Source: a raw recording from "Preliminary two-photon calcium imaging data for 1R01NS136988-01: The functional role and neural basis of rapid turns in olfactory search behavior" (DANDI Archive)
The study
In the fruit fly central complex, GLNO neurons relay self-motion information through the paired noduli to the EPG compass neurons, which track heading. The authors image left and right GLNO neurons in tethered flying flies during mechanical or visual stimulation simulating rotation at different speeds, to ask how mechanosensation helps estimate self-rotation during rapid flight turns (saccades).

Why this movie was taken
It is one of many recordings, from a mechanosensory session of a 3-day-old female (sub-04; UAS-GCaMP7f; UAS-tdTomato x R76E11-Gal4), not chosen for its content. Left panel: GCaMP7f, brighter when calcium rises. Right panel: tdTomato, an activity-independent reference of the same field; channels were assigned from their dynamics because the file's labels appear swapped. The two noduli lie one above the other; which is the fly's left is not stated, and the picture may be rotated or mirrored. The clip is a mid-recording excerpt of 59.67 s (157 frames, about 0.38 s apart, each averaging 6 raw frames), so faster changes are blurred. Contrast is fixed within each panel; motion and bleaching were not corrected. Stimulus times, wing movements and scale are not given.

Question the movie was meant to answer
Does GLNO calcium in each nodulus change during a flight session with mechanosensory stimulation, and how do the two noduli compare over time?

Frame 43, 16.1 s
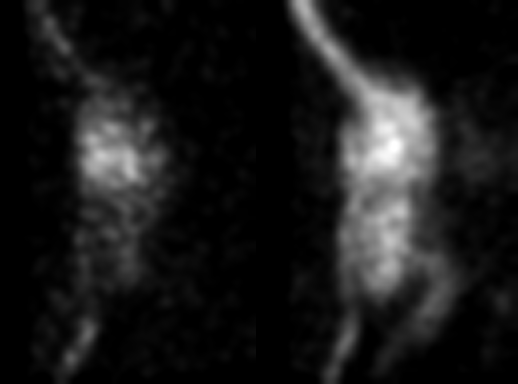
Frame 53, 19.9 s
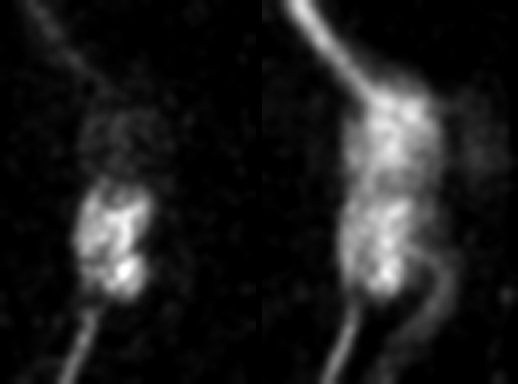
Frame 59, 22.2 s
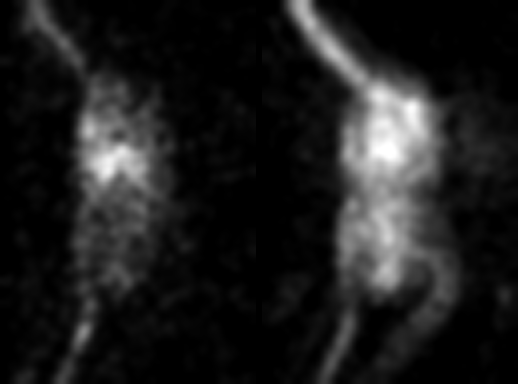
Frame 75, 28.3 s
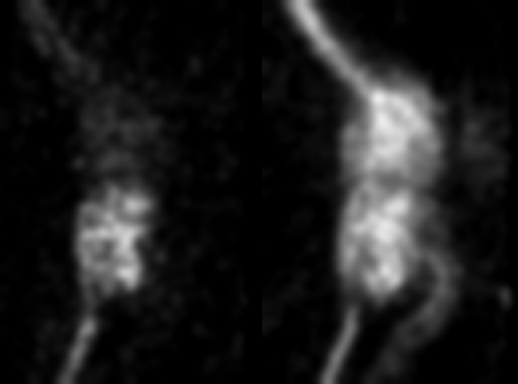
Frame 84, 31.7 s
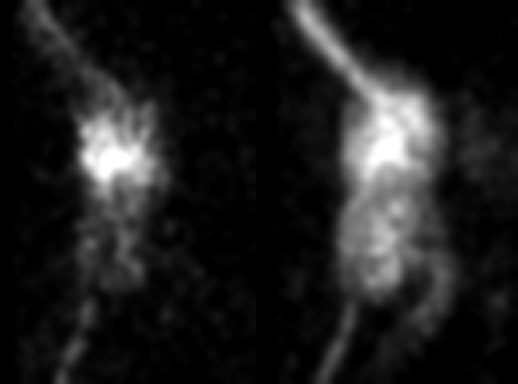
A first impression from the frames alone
Beat-like tissue shifts every ~5 s may recruit the two GLNO sides in strict alternation, as a hidden alternating stimulus would. The notes time brief shifts at 16.4, 21.0, 30.2, 35.6, 40.2, 45.1, 49.7, 54.3 and 59.3 s. Pairing each shift with the side active or rising in that frame gives upper, lower, (missing beat), lower, upper, lower, upper, lower, upper, lower. If the missing beat near 25.8 s counts as upper, the order never breaks. At 45.1 s the upper arbor briefly interrupts strong lower activity, which looks like an imposed counter-pulse. An open-loop jolt or rotation that changes direction each time would explain this, with the fly's own turning attempts filling the intervals. The recording would then contain its own stimulus markers and could separate imposed from self-generated activity. Caveats: I found the order after the fact, the 35.6 s side is ambiguous because the lower arbor is intense one frame later, and neither the beat nor its phase is evident before about 16 s.

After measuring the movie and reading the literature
One fly's brain shifts and turn-signal switches align
In one of six flies the brain slid the same way about every 4.8 seconds, and after all 8 slides that could be followed the more active of two turn-signalling neuron groups had changed over about two seconds later, but whether a stimulus, the fly's own movement or chance caused this is untested.

GLNO neurons carry turning signals into the noduli. The reader proposed that brain shifts every ~5 s mark a hidden stimulus that alternates direction and recruits the sides in turn. The stimulus log and wingbeat trace are not available, so cause is untested.

The shifts are real: 9 of 9. Blank frame edges, which I infer come from upstream stabilization, give movement independent of calcium, with period 4.775 s and scatter 0.18 s. Its spectral peak is significant (p = 0.018). No large shift occurs on the extrapolated grid before 16 s, and the beat near 26 s is weak.

The side order is also there: 9 of 9 in the exact frames, whether by factorization, fixed regions or tdTomato normalization. Around it the order is looser, 6 or 7 of 9 in the four preceding frames, and then reverses. After 8 of 8 testable beats the other side dominates at 1.5-2.3 s. This corrects my first draft, which called the order one frame wide. In this fly, side switching is phase-aligned with the beat at two beats per cycle, with steady phase from 16 to 60 s (60 and 68 degrees) but not before.

How surprising is that? It depends on the null. The reversal count is rare (p = 0.0085 or less) but I chose its window afterwards; a test without lag choice gives p = 0.058, 0.0014 and 0.090 under three nulls. Strict alternation with blind-picked beats gives p = 0.12-0.23. None of five other flies shows either effect, though none has a regular beat. Six-frame averaging and a one-minute excerpt with nine beats leave room for coincidence.

Against an alternating jolt, all nine shifts go one way; a search for opposite shifts found none from 31 to 60 s, while six beats continued. The beat's side was already dominant a frame earlier in 6 of 9 cases. The three mechanosensory flies share no time course, whereas the three visual flies do align in recording time (r = 0.43-0.64, p < 0.01). Randomised or manually started stimuli would escape that comparison. For the reader's idea stand the regular period, the parity-locked reversals and power at 9.55 s (p = 0.027).

I favour a self-generated movement (65%), either coupled to the fly's turning drive or aligned by chance, over an alternating stimulus (17%). Muscle-driven brain motion is known, as is opposed nodulus activity during turning in P-EN neurons. What is left as new is a one-fly alignment of brain shifts with GLNO switching. The recorded wingbeat and stimulus logs could decide it.

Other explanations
(1) Imposed stimulus alternating in direction, ~17%. For: regular beat, 9/9, 8/8 reversals, D power at 9.55 s. Against: one shift direction, no large beats before 16 s, weak beat at 26 s, activity often leading, no shared course across mechanosensory flies. Random or manually started stimuli would escape that last test, and an alternating stimulus could move the brain one way.
(2) Imposed periodic stimulus of one direction, ~10%. For: regular, same direction, raised summed activity. Against: gaps as above; would not by itself make sides alternate.
(3) Within the 65%: self-generated coupling (~35%) against coincidence (~30%). For coupling: rate of change of D tracks movement at or just after it in all three mechanosensory movies (peak r 0.34, 0.36, 0.24) against at most 0.19 in the visual ones. For coincidence: post-hoc choice, lag-free p = 0.058 and 0.090, 0 of 5 repeats.
(4) Imaging artefact or analysis making the order, ~8%. Averaging six raw frames into 0.38 s blurs timing by up to about a frame, and the 59.67 s excerpt supplies only nine beats, so averaging and excerpting could sharpen or supply the coincidence. Stabilization and a single plane leave axial motion unmeasured. tdTomato in the arbors varies from 0.83 to 1.18 of its median at beats and follows GCaMP7f (r = 0.94, 0.90), probably bleed-through; but the arbors change several-fold in opposition and 9/9 survives normalization.

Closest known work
PMC5440168 (opened, passages), the nearest on the activity: P-EN calcium in the paired noduli correlates with rotational velocity in walking flies. Same: left-right opposition tied to turning. Differs: P-EN not GLNO, walking, no brain-motion beat.
PMC12648594 (opened, passages), the nearest on the shift: the brain throbs when attached muscles twitch; cut muscle 16, glue the proboscis against regular extension. Differs: no period, no GLNO.
PMC10115446 (opened, passages): muscles 1 and 16 cut and proboscis waxed to reduce brain movement. Differs: no rhythm or noduli data.
PMC9477501 (opened, passages) and PMC6283239 (opened, passages): GLNO-to-PEN connectivity; a nodulus-1 neuron from line R76E11. Anatomy only.
PMC7793622 (opened, passages): LNa, another LAL-to-nodulus type, is tuned to airflow direction. Different cell.
Left as new: a single-fly, phase-locked relation between a ~4.8 s brain shift and GLNO side switching.

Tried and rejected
My first draft said the order falls apart off the exact frame and that no parity difference follows; checks contradict this (it reverses by 1.2-2.4 s), so I withdrew both and the verdict 'not supported'. The draft also quoted whole-noduli tdTomato stability (within 8%); per-arbor values vary more.
Other tests: residual registration, about 0.5 raw px jitter for the whole frame, no clear beat, since frames seem stabilized already. Upper-stalk tdTomato correlates with movement at -0.72 and the loop at -0.21; possible axial motion or bleed-through, unresolved. Switch-time clustering against beat phase: R = 0.41, p about 0.05, n = 18. Shared period of D in mechanosensory flies: 5.75 s, p = 0.052; a shared visual-fly movement period of 5.32 s, p = 0.023, shows movement rhythms may also occur without mechanical stimulation. Gap and early grid: side at 25.8 s in the nearest frame is L, not the required U (interpolated D +0.2), and does not flip; the three early grid times read L U U then U L L, so flips are 3 of 3 but parity is not kept.

